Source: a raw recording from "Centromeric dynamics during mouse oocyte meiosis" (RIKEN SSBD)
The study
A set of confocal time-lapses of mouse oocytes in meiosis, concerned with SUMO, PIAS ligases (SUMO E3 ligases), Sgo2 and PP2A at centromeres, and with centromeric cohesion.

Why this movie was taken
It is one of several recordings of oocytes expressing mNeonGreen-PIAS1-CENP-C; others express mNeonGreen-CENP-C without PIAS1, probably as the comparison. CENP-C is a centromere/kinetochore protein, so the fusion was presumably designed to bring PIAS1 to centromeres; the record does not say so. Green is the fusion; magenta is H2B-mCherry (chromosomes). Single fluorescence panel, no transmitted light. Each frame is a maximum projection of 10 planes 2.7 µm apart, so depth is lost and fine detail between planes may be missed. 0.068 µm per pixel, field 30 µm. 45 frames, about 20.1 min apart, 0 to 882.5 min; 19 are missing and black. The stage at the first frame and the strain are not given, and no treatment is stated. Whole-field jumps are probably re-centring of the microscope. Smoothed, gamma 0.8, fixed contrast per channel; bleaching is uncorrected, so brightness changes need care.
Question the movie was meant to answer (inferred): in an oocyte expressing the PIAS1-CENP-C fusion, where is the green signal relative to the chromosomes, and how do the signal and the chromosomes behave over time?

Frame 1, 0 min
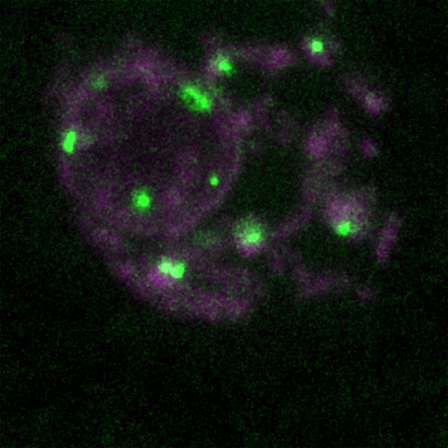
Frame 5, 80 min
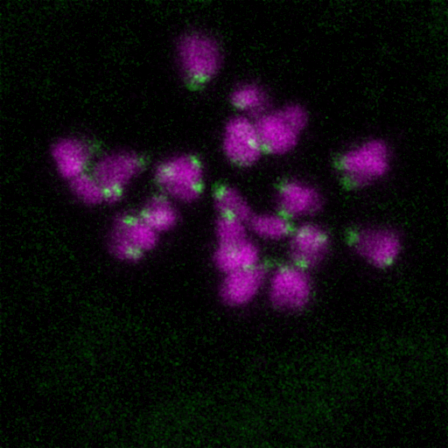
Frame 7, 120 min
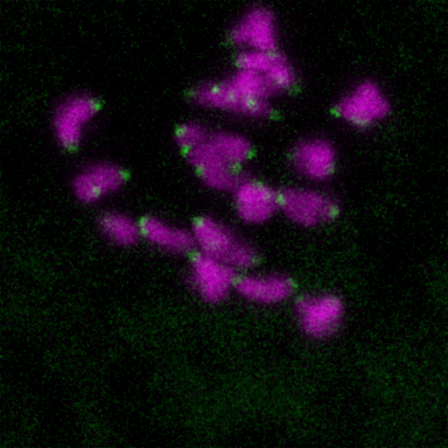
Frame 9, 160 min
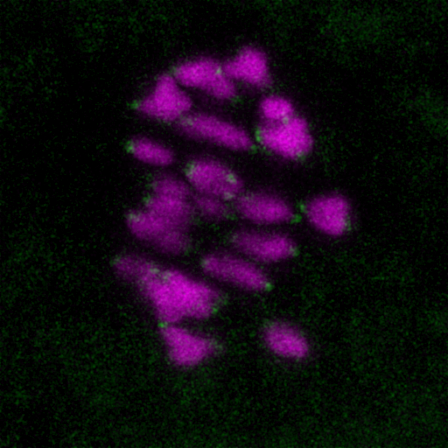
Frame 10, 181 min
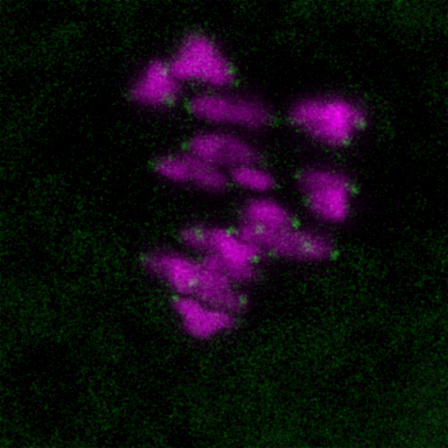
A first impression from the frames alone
Centromeres appear to lose the fusion during meiosis I while cytoplasmic signal rises. Frames: about ten bright foci at 0-20 min become many weaker foci at 80-120 min, and almost none stand out by 361-421 min, while diffuse cytoplasmic signal becomes stronger. Splitting clusters into single centromeres can explain the first drop, but not the decline after 120 min, when foci are already individual. Inference: bleaching of a stably bound pool together with continued translation of new, unbound fusion would give this pattern; so would release or turnover of the fusion, perhaps because PIAS1 or local SUMOylation changes how CENP-C binds. Companion CENP-C recordings cited in the earlier summary reportedly kept foci, so bleaching alone is less likely if imaging was alike. If real, the ligase is not held at centromeres for the whole of meiosis I, which changes how any cohesion phenotype is read.

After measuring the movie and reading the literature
PIAS1-tagged CENP-C fades from centromeres during meiosis I
In 3 of 3 mouse eggs the centromere label fell to between 3% and 46% of its early strength before the first division when the SUMO ligase PIAS1 was fused to CENP-C, while CENP-C alone kept at least two thirds in 3 of 3; stronger bleaching of the fusion is not ruled out.

The cause of this fading cannot be settled from these files: laser dose is not recorded, and there is no FRAP, unexposed oocyte, ligase-dead fusion or SUMO stain. What can be settled is whether the signal falls, and whether CENP-C alone does the same.

It falls. In this oocyte, after the clustered centromeres have separated, the top-20 focus score drops from 311 and 241 at 80 and 120 min to 22-23 at 361-421 min, with no clipping; the median of 40 drops to the noise floor. A few faint foci remain. The chromosome label is steady, and real 120 min foci pasted into late frames are recovered down to a quarter of their brightness. Change before 80 min cannot be measured per centromere.

The fusion fades in 3 of 3 oocytes analysed, and CENP-C alone fades less in 3 of 3. Late/early ratios on the top 20 are 0.08, 0.15 and 0.46 against 0.75, 0.81 and 0.67; on the median of 40 they are 0.03, 0.11 and 0.42 against 0.84, 0.86 and 0.83. Several facts hold this back. Control early frames are clipped, so their loss is understated. Two controls have one late frame each. L5 is a partial case and is close to its same-date control on some scores, although in unclipped frames it still loses 18-21% per hour against 5-6%. Chromosome-arm green falls in both constructs.

Cytoplasmic green rises clearly in 2 of 3 fusion oocytes. It is not the lost pool: the focal signal spread through the cell would add about 0.06 units per pixel, against about 35 seen (oocyte size assumed). New translation is the likely source (inferred), so the first reader's pairing is two events.

I put real loss from centromeres at about 60% and unequal bleaching at about 35%. CENP-C is immobile in mitosis in chicken cells, so a bleached pool would not be renewed, but on the same date the fusion loses 14-19% per frame against 0.5-1.7%. Projection and smoothing add scatter and treat both constructs alike. Within real loss, weak binding or exchange is the plainest cause. SUMO-driven eviction is suggested by human-cell work in which excess poly-SUMO depletes CENP-C, but is untested here.

The probable source, Ding et al. 2018, could not be read, and its Figure 2A may show this. If exposures were equal, later phenotypes in such oocytes should not be assumed to come from PIAS1 still concentrated at centromeres.

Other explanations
1. Bleaching of an immobile bound pool, with stronger illumination of the fusion recordings (about 35%). For: exposure not in the record; CENP-C is reported immobile in mitosis in chicken cells (PMC8942963), so bleached molecules would not be replaced; the fusion could be dimmer and exposed harder; L20 and L23 lose faster early than late; controls fade slightly. Against: same date and interval, yet loss per frame over 80-422 min is 19% and 14% (L20, L23) against 1.7% and 0.5% (L2, L9), so it would take roughly ten times the effective dose.
2. Sub-case of real loss: PIAS1, through local SUMOylation, evicts CENP-C (about 15-20%). For: poly-SUMOylation strips CENP-C in human cells (PMC6726658, PMC10172491). Against: chromosomes still segregate in all three fusion oocytes; SUMO not measured.
3. Sub-case: the bulky fusion binds less well, exchanges or is displaced by endogenous CENP-C (about 30%). Needs no SUMO activity; not separable from 2.
4. Sub-case: degradation of bound fusion (about 10%). Against a general form: free green rises in 2 of 3.
5. Cluster splitting, defocus or rising background as the whole cause (under 5%): checks.
6. Chromosome-arm green also falls in both constructs (L20 27 at 80 min to 17 at 421; CENP-C L18 254 to 39 between 90 and 406 min). That haze is not fusion-specific and shows that some green loss happens without PIAS1.

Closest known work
Nearest: PMC6726658 (passages read): SENP6 knockdown raises poly-SUMO on CCAN proteins and depletes CENP-C from chromatin in human cells. Same: CENP-C lost when SUMO is raised. Differs: protease loss rather than a fused ligase, cycling human cells, fixed or biochemical. What is left as new: a live time course in mouse oocyte meiosis I in which a PIAS1-CENP-C fusion fades and CENP-C does not to the same degree; SUMO was not measured here, so the mechanism is not shared ground.
PMC10172491 (passages read): review, hyperSUMOylation delocalises CENP-C, T, I and H, with p97 removal proposed.
PMC6981222 (passages read): SENP6 loss removes CENP-A in S, G2 and G1.
PMC8942963 (passages read): CENP-C immobile in mitosis, chicken DT40; fits retention here, and also favours bleaching.
PMC13679647 (passages read): exogenous CENP-C in mouse oocytes rescues weakened centromeres; no PIAS1.
PMC6892545 (abstract only): Ulp2 prevents kinetochore hyper-sumoylation in yeast.
PMC12436617 (passages read): cites Ding et al. 2018.

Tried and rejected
L5 acceleration as evidence against bleaching: withdrawn, early frames clipped. A single brightness score: replaced by three. Rising background hiding foci: rejected by injection. Defocus: rejected by steady H2B. Released pool as the source of the cytoplasmic rise: rejected by mass balance, which relies on an assumed oocyte size. Comparison after anaphase dropped, because chromosomes compact and leave the field. Max projection: keeps only the brightest plane and planes are 2.7 µm apart, so single foci can be missed between planes; this adds scatter but applies to both constructs and would not give a steady decline in one. The movies are smoothed and clipped 8-bit copies with missing frames. PIAS L7 and CENP-C L10 not opened (limit of five). Searches found no PIAS1-CENP-C paper. My first draft contained a remark counting noise peaks by bivalent; it had no measurement behind it and is removed.

